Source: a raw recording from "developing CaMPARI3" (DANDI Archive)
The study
CaMPARI is a fluorescent calcium sensor that violet light converts permanently from green to red while calcium is high. It also dims reversibly when it binds calcium, so it can follow activity live, with the opposite sign to GCaMP. To develop CaMPARI3, candidate variants and CaMPARI1 were expressed in mice with viral vectors and compared by two-photon imaging of visual cortex.

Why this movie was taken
It is one of many such recordings. CaMPARI1 variant 18 was delivered by retro-orbital injection of a PHP.N-capsid virus to living mouse phpV18-2 (60 days old), imaged at 950 nm, 90 µm deep by the recording's name, during visual stimulation of unrecorded type and timing. Left: fluorescence, fixed contrast; darker can mean higher calcium. Right: same area, fall below each pixel's 85th percentile in this clip, in noise units (black 1, white 11). The clip is raw frames 7841-9640 of 9640, taken at 30 Hz, 12 averaged per frame: 150 frames, 0-59.6 s. It is smoothed in time (0.40 s) and space, more on the right. The 172 x 172 pixel crop and excerpt were picked using the authors' traces, not at random. No motion or bleaching correction; mottle, movement, bleaching, stray light or vessel shadows can show. Scale not recorded; view may be rotated or mirrored.

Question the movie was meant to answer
Does this variant's fluorescence change during visual stimulation, and if so where and when?

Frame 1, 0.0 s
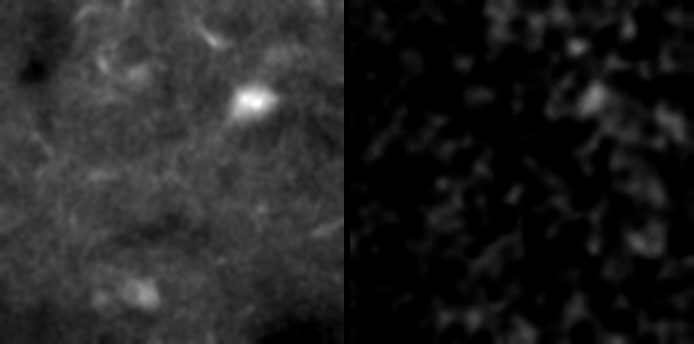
This is superficial visual cortex in a living mouse, about 90 µm down, probably layer 1 or the layer 1/2 border, where a few cell bodies sit in a dense felt of dendrites and axons. Several cells carry enough CaMPARI1 variant 18 to stand out: one very bright soma, a dimmer pair of bodies, and a faint dark-centred ring that is probably a cell with sensor kept out of its nucleus. Short bright strands are probably processes, the diffuse glow is neuropil, and the dark patches may be vessels or their shadows.

When a neuron fires, voltage-gated channels admit calcium. Calcium-loaded calmodulin in the sensor then grips its partner peptide and shifts the chromophore to a dimmer state; as calcium is cleared and leaves the sensor, the green fluorescence recovers. Recovery may lag the calcium, because purified CaMPARI1 releases it at about 0.29 per second, a half-time near 2.4 s (PMC6202339); this variant's own rate is not known here. Activity should therefore appear as transient dimming. Brightness between cells mainly reflects expression, so a bright cell is not necessarily a quiet one. The test is whether visual drive dims particular cells, and when.

At the start, most of the tissue sits within about 1.5% of its own bright reference, suggesting low calcium. The brightest soma is about 5% below its reference, clearly more than its surroundings. It may already hold raised calcium from firing just before the clip, although one frame cannot exclude a small displacement.

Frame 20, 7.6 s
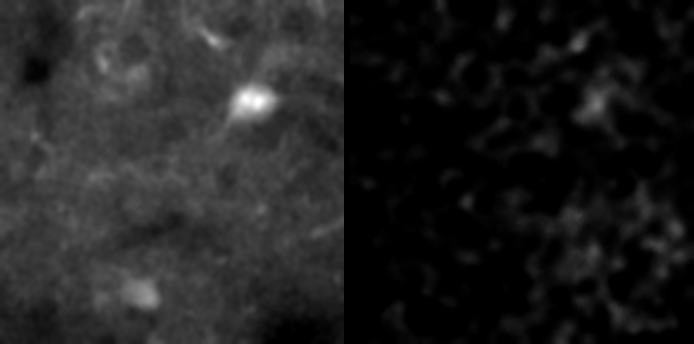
The bright neuron recovered from its initial dim state and then dimmed again, a probable calcium transient of its own. Its soma climbed from 5% below its reference to just above it by 5.6 s, then fell nearly 5% by 7.6 s, while the neuropil lost only about 1% from its own reference. The dimming covers both ends of the cell body. A burst of spikes could do this: calcium enters the soma, binds the sensor and dims it within about 2 s, without the surrounding axons and dendrites following. The earlier recovery fits calcium leaving the sensor after firing that preceded the clip.

The neuropil drifted more gently in the same direction. It brightened by 2-3% until almost no deficit remained at 5.2 s, then slipped back slightly. Changing arousal or common synaptic input could cause such a shared swing, as could small changes in collected light. No sideways movement or loss of fine detail accompanied the soma's fall, so displacement is not the favoured explanation for it.

The dimmer pair and the ring-shaped cell show no distinct dimming, so they probably had no large calcium rise.

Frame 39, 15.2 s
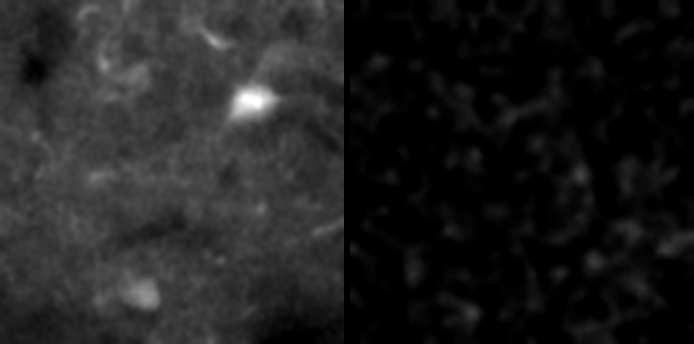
The bright neuron recovered slowly from a probable calcium transient while the rest of the cortex changed little. Its soma was still 4-5% dim at 8.0-8.4 s, when the neuropil was within 1% of its bright reference. It had regained about half of that by 10.0 s and was fully recovered by about 12 s. That pace is close to the calcium release rate of purified CaMPARI1 (half-time about 2.4 s, PMC6202339), so the sensor's unbinding, rather than pumps and exchangers alone, may set it. The soma then stayed close to its reference to 15.2 s.

The neuropil was near its reference by 11-13 s, though a patch on the far side of the bright soma lingered, and faint scattered deficits returned by 15.2 s. The soma barely joined these, which supports calcium inside this cell as the source of its earlier dimming.

The ring-shaped cell showed a faint arc of dimming near 8.8-9.2 s, which could equally be a small shift at its edge. The dimmer pair showed no convincing response.

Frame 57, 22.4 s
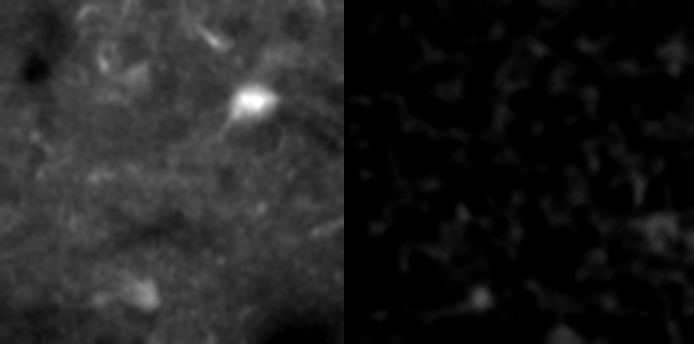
Most of the imaged cortex stayed near its apparent low-calcium state, and no cell produced a sustained response. The brightest soma held close to its bright reference throughout, so it gave no sign of a firing burst large enough for this sensor to report.

The neuropil again brightened and dimmed weakly, with almost no deficit at 16.4 s and scattered traces afterwards. Deficits kept returning in the neuropil on the far side of the bright soma from the ring-shaped cell, but in shifting patches. Local synaptic or dendritic calcium could do this, as could uneven brightness or movement, and no single process stands out.

The one new feature is a compact deficit on one flank of the dimmer pair's brighter body at 22.4 s, where that body also looks narrower. This could be the start of a calcium rise, but dimming confined to one side also fits a small tissue shift. Persistence and spread across the soma would favour calcium.

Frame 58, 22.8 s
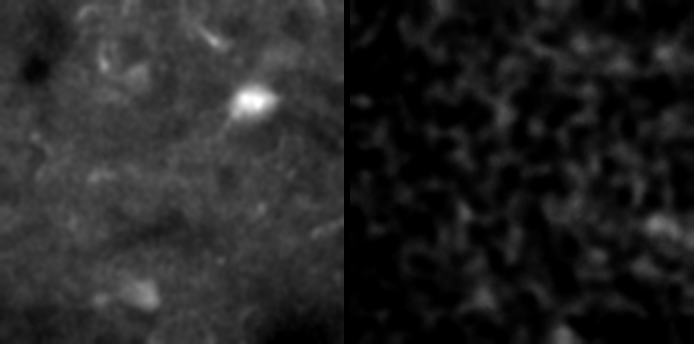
The neuropil dimmed together by about 1.5% within 0.4 s, with weak deficits now spread across much of the field and between cell bodies rather than in any one neuron. If this is calcium, many axons and dendrites were loaded almost at once, as a shared volley of visual or arousal-related input could cause. The brightest soma lost about the same fraction of its fluorescence, so it joined the shared change and did nothing of its own. Because bright soma and diffuse neuropil fell in proportion, a common loss of light remains as good an explanation as calcium. One step is also too brief to separate a response from the earlier flicker.

The dimmer pair's flank deficit has faded and become diffuse instead of spreading across the soma. That weakens the suggested calcium onset and favours a small shift or noise. The neuropil patch beyond the bright soma, near a short process, persisted and strengthened slightly.

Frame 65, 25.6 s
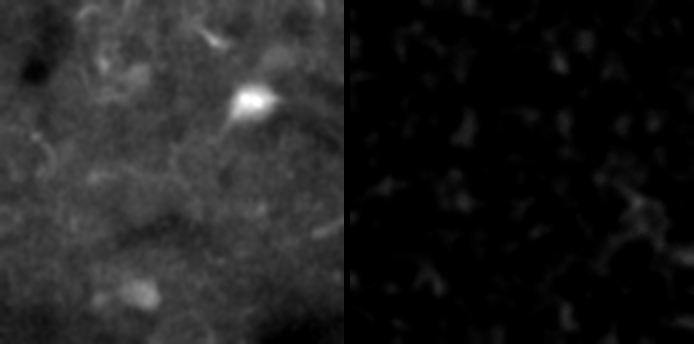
The neuropil completed a brief shared dimming and recovered. Deficits deepened to about 3.4% at 23.2-23.6 s, strongest around and beyond the bright soma and weaker on the opposite side of the field, then were largely gone by 24.8-25.6 s. A rise and fall within about 3 s would suit a volley of input to many axons and dendrites, followed by calcium clearance and release of the sensor. Most of the recovery took about 1.5 s, somewhat quick for a sensor releasing calcium as slowly as purified CaMPARI1 (half-time about 2.4 s, PMC6202339), though this variant may be faster.

The bright soma dimmed and recovered by about the same fraction as the neuropil, so nothing marks firing of its own. The process tapering from it dimmed slightly more than its surroundings, but fine strands elsewhere faded only in proportion to overall brightness and stayed in place. The tissue therefore gives no clear sign of sideways movement or blur. A small axial shift or common loss of light remains possible, but the unevenness across the field means uniform light loss alone would not explain it.

The dimmer pair gave no sustained response. The neuropil patch beyond the bright soma outlasted the rest but shifted and faded by 25.6 s, so local calcium there remains only a possibility.

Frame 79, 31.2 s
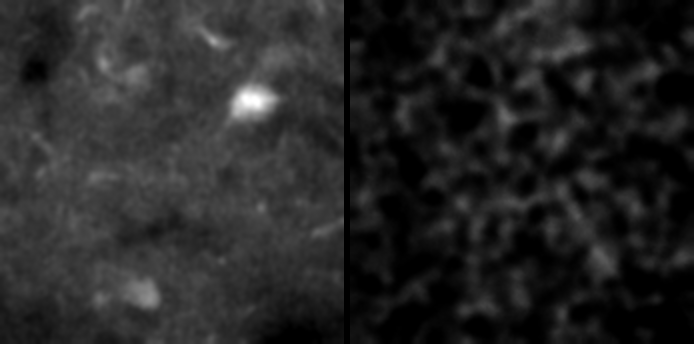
The neuropil went through two more shared dimmings, the second about as strong as the 23 s episode. It fell nearly 2% by 28.0 s, was back at its reference by 29.2 s, then dropped 3% by 31.2 s as deficits joined into a mesh across most of the field within 0.8 s. If this is calcium, many axons and dendrites loaded nearly together, as common visual or arousal-related input could cause. Repetition alone does not tie it to the stimulus, whose timing is unknown.

Fine structure kept its position and its contrast relative to the diffuse glow, so sideways movement or blur does not explain the fall. A slight axial shift or a common change in collected light cannot be excluded.

The bright soma lost a little over 2%, no more than its surroundings, and the dimmer pair likewise followed the field. The dimming at this point is therefore shared rather than cell-specific.

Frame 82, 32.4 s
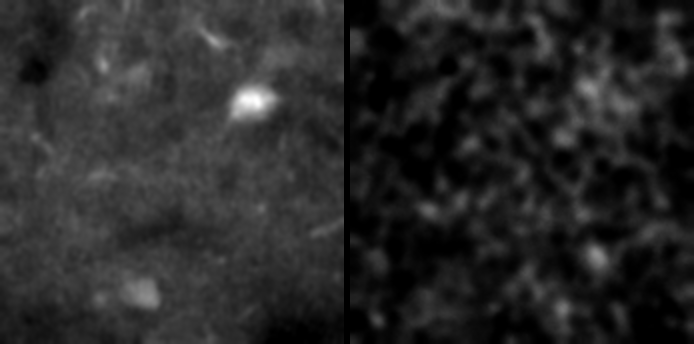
The bright neuron may be starting another calcium rise on top of the shared neuropil dimming. Its soma fell from about 2% to 5.6% below reference between 31.2 and 32.4 s, while the neuropil held near 3%, with dimming first on one flank and then at the opposite end of the cell. Calcium entering the soma as the cell spikes would bind the sensor and dim it over about a second like this.

The immediate surroundings are also 4% dim, so this onset is less cell-specific than the dimming near 8 s, which came with almost no neuropil change. The start of the tapering process is about 8% dim, a few per cent beyond the neuropil. Fine detail elsewhere is undiminished, which argues against blur. Filling of the soma, then recovery later than the neuropil, would favour calcium.

A separate compact neuropil deficit beyond the soma has stayed in place and strengthened since 31.2 s, perhaps local calcium in a process, though random patches reach similar size. The dimmer pair dims only with its surroundings.

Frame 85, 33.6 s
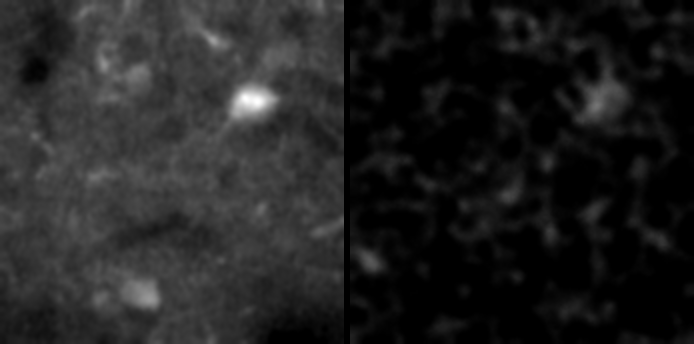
The bright soma now shows a probable calcium rise of its own, because it stays dim as the neuropil recovers. Its deficit filled most of the cell body by 32.8-33.2 s, reaching about 6%, and was still 5.5% at 33.6 s. Over the same interval the shared neuropil deficit halved, from about 3% to 1.6%. A burst of spikes could do this: calcium entering the soma keeps the sensor bound and dim for longer than in the surrounding axons and dendrites.

Both ends and both sides of the soma are dimmed about equally, as calcium filling a cell body would produce. A sideways displacement would instead brighten one edge and dim the other, and none is apparent. The deficit is still modest and already weakening slightly, so spiking is probable rather than shown.

The process base recovers faster than the soma. The compact neuropil deficit beyond the soma faded with the rest, and the dimmer pair has returned to its bright reference.

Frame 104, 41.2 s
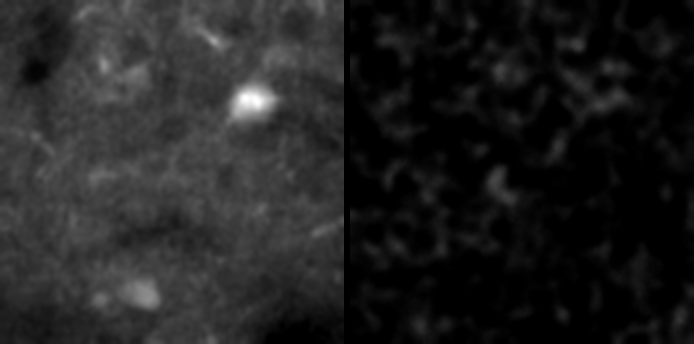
The bright soma has recovered, completing the rise and fall expected of a brief calcium transient. Its deficit was half gone by 34.8 s, about 2 s after the peak, and vanished by 36.4-36.8 s. The slow tail probably reflects the sensor releasing calcium as much as pumps and exchangers clearing it, since purified CaMPARI1 unbinds with a half-time near 2.4 s (PMC6202339). The neuropil was nearly clear by 34.4 s, so the soma outlasted it. This supports the spiking reading, but unknown stimulus timing means it cannot show a visual response.

Weak neuropil deficits spread again by 39.2 s, at about 2%, and persisted in shifting patches. The soma slid down with them and by 40.8-41.2 s was a little over 3% dim, about twice its surroundings, with a band of dimming crossing it. This could be a small second calcium rise, but it is weak and uneven, and noise or slight movement could produce it. The dimmer pair and ring-shaped cell still give no distinct, sustained response.

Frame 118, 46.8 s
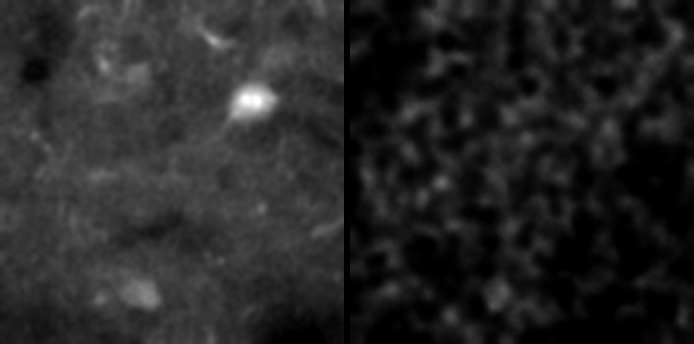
The neuropil recovered almost completely, then dimmed together in one of the widest shared episodes so far. Deficits faded by 43.2-44.0 s, crept back weakly at 44.8-46.0 s, then joined into a mesh 3% deep across much of the field by 46.8 s. Common synaptic or arousal-related input could load many axons and dendrites this quickly. Fine detail faded only in step with overall brightness and did not shift, so blur is not the cause, though a slight axial shift or common loss of light is not excluded.

The bright soma stayed about 3% dim until 42.4 s, returned to its reference by 44.0 s, and at 46.8 s is dimmed by about as much as its surroundings. It therefore shows no separate burst here.

The brighter body of the dimmer pair did more. It was already 6% dim at 46.4 s, before the neuropil had fallen far, and reached 8% at 46.8 s, over twice the neuropil change and equally in both halves of the body. A calcium rise in this cell is possible, but same-sized patches of neuropil occasionally stray almost as far by chance.

The ring-shaped cell kept a compact deficit near its rim at 43.2-44.0 s while its surroundings were bright; local calcium or a small edge shift could explain it.

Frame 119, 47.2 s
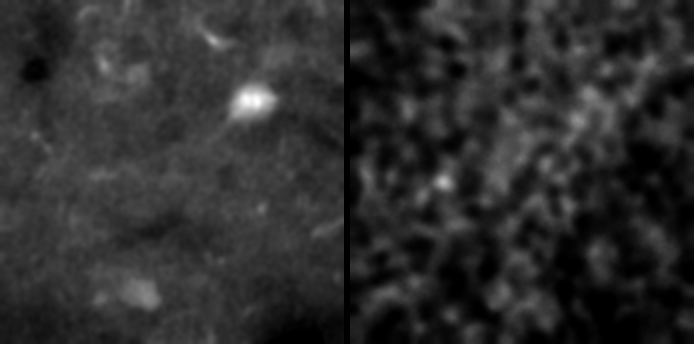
The shared neuropil dimming deepened within 0.4 s and the bright soma now begins to exceed it. The neuropil is over 4% dim, most densely between the ring-shaped cell and the bright soma and less so at the far side of the field. If this is calcium, a common volley is still loading many axons and dendrites, as visual or arousal-related input could do. The unevenness means a uniform loss of light would not be enough.

The bright soma fell from 3.5% to nearly 6% below reference, with deficits on its flank, along its lower edge and at the base of its tapering process. Calcium entering the cell body and proximal dendrite could begin this way, as it seemed to near 32 s. Its lead over its immediate surroundings is still only about 1%, so another burst remains only possible.

The brighter body of the dimmer pair remains about 8% dim, nearly twice the neuropil, keeping alive the suggestion of calcium entry there. A compact neuropil spot well away from the somata also strengthened, but patches of that depth appear by chance elsewhere in the field.

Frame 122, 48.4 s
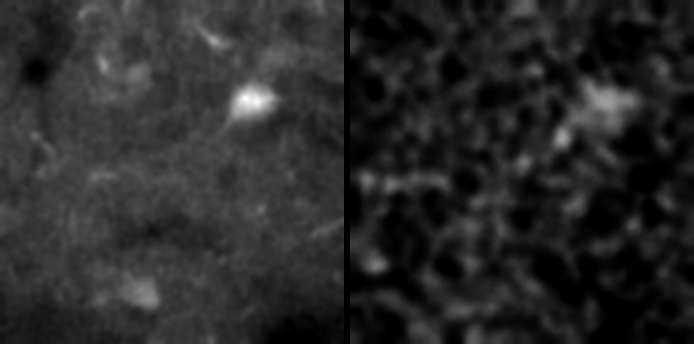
The bright neuron is giving another probable calcium transient, on top of a strong shared dimming. Its soma filled with deficit by 47.6-48.0 s, reaching over 8% against a neuropil peak just under 5%, and was still 7% dim at 48.4 s when the neuropil had eased to about 3.4%. A burst of spikes could do this, with calcium entering through voltage-gated channels in the soma. The near-uniform dimming across the cell body, with no detectable displacement, supports calcium.

At 48.0 s a broken line of deficits ran from the soma along the tapering process, which was about 9% dim. Spikes spreading back into a dendrite could load it this way. The process also dimmed beyond the neuropil in the shared episodes at 23 and 32 s, however, including the first, when the soma did not respond. Its dimming may therefore reflect input shared with the neuropil rather than the soma's own spikes. A separate narrow band lies over a faint strand farther along roughly the same course, but continuity across the gap is unproven.

The brighter body of the dimmer pair is still about 6% dim, past its peak, so a weaker, earlier calcium rise there remains possible.

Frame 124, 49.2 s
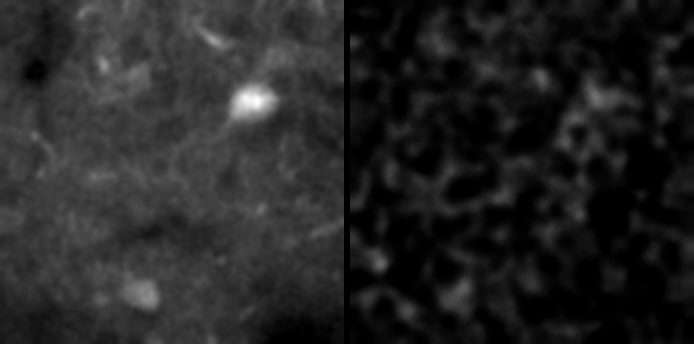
The bright neuron has begun to recover, but incompletely. Its soma rose from over 8% below reference at 48.0 s to about 5% at 49.2 s, so more than half of the deficit remains, strongest on the upper part and the end away from the process. Incomplete recovery this soon is expected if the sensor releases calcium about as slowly as purified CaMPARI1 (half-time near 2.4 s, PMC6202339), whatever the speed of pumps and exchangers.

The tapering process and the surrounding neuropil brightened over the same 0.8 s, as did the distant narrow band. Their shared timing is weak proof that the band belongs to this cell, because the whole field is recovering.

The fainter member of the dimmer pair is now about 8% dim, its deepest point so far, while the neuropil is only 2-3% dim. Local calcium is possible, but the body is small and faint and patches of that size can stray nearly as far by chance. The brighter member is returning towards its reference.

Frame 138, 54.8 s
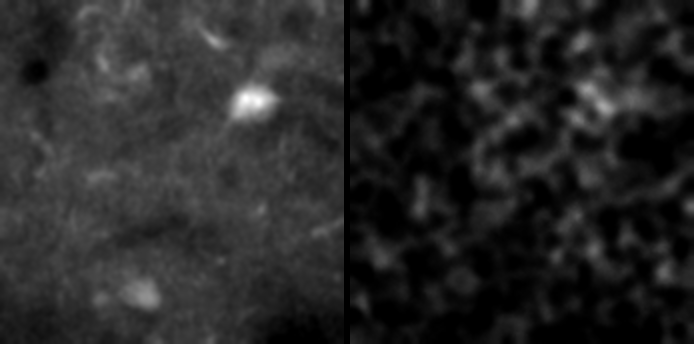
The bright neuron finished a slow recovery and then had another probable calcium rise. Its soma stalled at nearly 6% dim until 50.0 s, then rose to about 2% below reference by 51.6 s. Weak further spiking or slow release of calcium by the sensor could prolong recovery in this way; there is no distinct new fall near 50 s. It did not regain its full reference, while the neuropil came within 1% of its own.

From 52.0 s the soma dimmed again, reaching 7% at 53.2-53.6 s against about 3% in the neuropil. Dimming also ran along the tapering process, which was 8% dim. Calcium entering the soma and a connected dendrite during spiking would give this pattern, though the process has dimmed in earlier shared episodes too. The soma recovered only to 5.5% by 54.4 s before slipping back to 6% at 54.8 s as the shared mesh deepened again, so the next rise may already be building on this one.

The fainter member of the dimmer pair recovered by 50.8 s, and the brighter one dimmed only slightly with the field. Without stimulus times, none of this shows visual drive.

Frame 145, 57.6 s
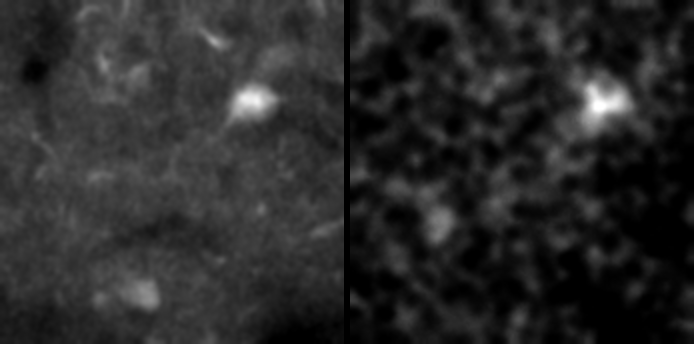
The bright neuron is showing its strongest and longest probable calcium rise so far, likely from sustained spiking in which calcium enters faster than pumps and exchangers remove it. Its deficit spread from a diagonal band to most of the soma by 55.2-55.6 s and deepened from 6% to nearly 10% by 57.6 s. Slow calcium release by the sensor could also help successive bursts to summate, because the cell had not recovered from its previous dimming.

The shared neuropil dimming stayed near 3% throughout, rising slightly to 3.5% at 57.6 s. The soma's further fall is therefore its own, now almost three times the neuropil change. The cell keeps its position, fine detail around it stays sharp, and all parts of the soma dim together, which makes blur, displacement or loss of light weak explanations. The start of the tapering process was 8% dim at 56.0 s, then eased to about 6% while the soma continued to fall.

A compact neuropil deficit far beyond the process grew from 56.8 s and held its place. It could be local calcium in a neurite, but is no deeper than chance patches in other frames. The dimmer pair stayed near the neuropil level.

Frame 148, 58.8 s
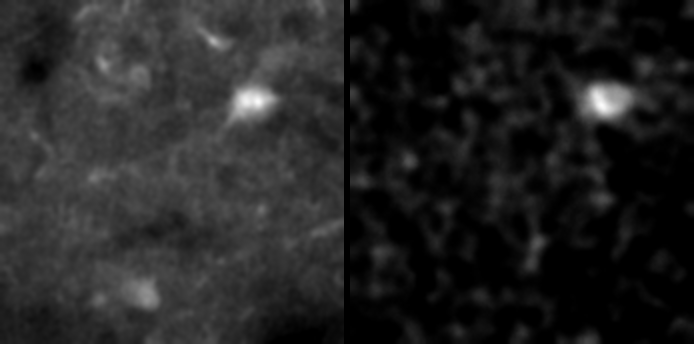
The bright neuron's calcium rise peaked and has begun to fall, giving the movie's clearest cell-specific response. The deficit filled the soma by 58.0 s at about 11%, more than three times the neuropil change, and stayed strong at 58.4 s before easing to 9% across the cell body by 58.8 s. Sustained spiking probably kept calcium entering until about 58 s, after which calcium entry slackened and sensor started to unbind.

A faint line of deficit along the tapering process at 58.0-58.4 s was nearly gone by 58.8 s. Thin neurites often clear calcium faster than somata because they have more membrane per volume, but this line is close to the mottle and faded as the neuropil brightened.

The neuropil meanwhile eased from 3.4% to about 2% below its reference, and fine detail stayed sharp and in place. A soma still 9% dim in tissue that looks in focus argues strongly against defocus or lost light. The distant neuropil patch weakened, and the dimmer pair did not respond. Visual drive remains untested without stimulus times.

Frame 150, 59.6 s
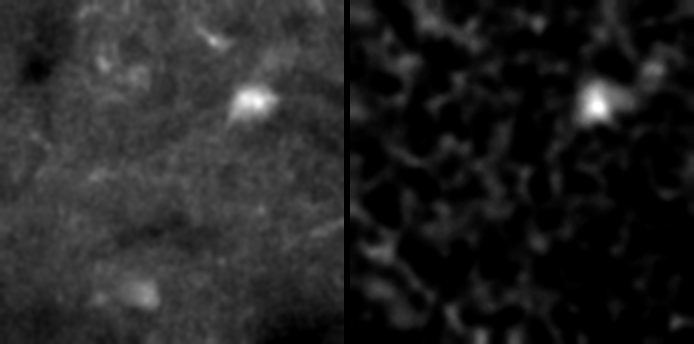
The bright neuron's recovery has paused, and the clip ends with its calcium signal still high. The soma was about 8.5% dim at 59.2 s and 9% at 59.6 s, little different from 58.8 s, while the neuropil held at about 2%. Its calcium may have stayed raised through further spiking, although 0.8 s is also short for a sensor that may take seconds to release calcium. The whole soma remains dim. The half at the base of the tapering process is slightly dimmer, at about 10%, than the far half, at about 8%; such a small difference in the last frame could be noise or slight displacement, because calcium usually evens out across a soma quickly.

A compact deficit beside the soma, on the side away from the process, showed by 59.2-59.6 s; local calcium in a neurite is possible, but chance patches are as deep. The brighter member of the dimmer pair is about 4% dim, not distinct from its earlier swings.

Overall, this variant probably reports repeated activity in one neuron, weakly in the first 10 s and then increasingly after 32 s, but visual drive cannot be judged without stimulus times.

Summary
In superficial mouse visual cortex, firing neurons admit calcium, which binds this CaMPARI1 variant and reversibly dims it; fluorescence recovers as calcium is cleared and leaves the sensor. Weak dimmings of 2-5% came and went across the neuropil, most strongly near 23, 31-33 and 47-48 s, and persisted at about 3% from 53 to 58 s. They brought no detectable sideways shift or loss of fine detail.

The brightest neuron showed probable calcium rises of its own. It began the clip 5% dim and recovered by 5.6 s, then fell nearly 5% by 7.6 s, with almost no neuropil change, and recovered by about 12 s. From 12 to 31 s it only followed the neuropil. It dimmed 6% near 33 s, recovering by 36.8 s; over 8% at 48.0 s, recovering slowly to 51.6 s; and 7% at 53.2-53.6 s. The strongest, longest event built from about 55 s, reached 11% at 58.0 s, and was still 9% at the end. The brighter body of the dimmer pair dimmed 8% at 46.8-47.2 s, a possible response, and the ring-shaped cell gave none.

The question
The movie answers this partly. The sensor's fluorescence probably does change: one neuron dims repeatedly, most clearly at 57.6-58.8 s, when its soma was 9-11% dim against 2-3.5% in the neuropil and nearby anatomy stayed sharp and still. The dimming at 7.6-8.4 s is smaller but similarly cell-specific; those near 33, 48 and 53 s coincide with shared dimming but exceed or outlast it. Shared neuropil dimmings are ambiguous between calcium, slight axial movement and changes in collected light, although their unevenness argues against uniform light loss alone. Whether stimulation caused any event cannot be judged, because stimulus type and timing are unrecorded. The excerpt was also chosen using activity traces, so it cannot show how often cells respond.

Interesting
1. The soma's dimming takes 2 s or more to halve after the 8 and 33 s events. Purified CaMPARI1 releases calcium with a half-time near 2.4 s (PMC6202339), so the sensor rather than the cell's pumps may set this pace, and closely spaced bursts could summate, as they may after 52 s. Confidence is moderate, since this variant's own kinetics are unknown. Simultaneous cell-attached recording would separate sensor lag from continued spiking.

2. The neuron's tapering process dimmed a few per cent beyond the neuropil near 32, 48 and 53 s, but also slightly at 23 s, when the soma did not respond. Spikes spreading back into a dendrite could explain the former, and shared synaptic input the latter. Confidence is low, because the process is thin and close to the noise. Motion-corrected imaging with a calcium-insensitive second fluorophore, plus tracing of the process, would test it.

3. Three soma events began during shared neuropil dimming, near 32, 47 and 53 s, but the 8 s event came without one and the 23 s episode brought no soma event. Shared input might help to recruit this neuron without being necessary or sufficient. Confidence is low, since the shared dimming may not be calcium. Repeated trials with stimulus, pupil and running records would show whether the link holds.

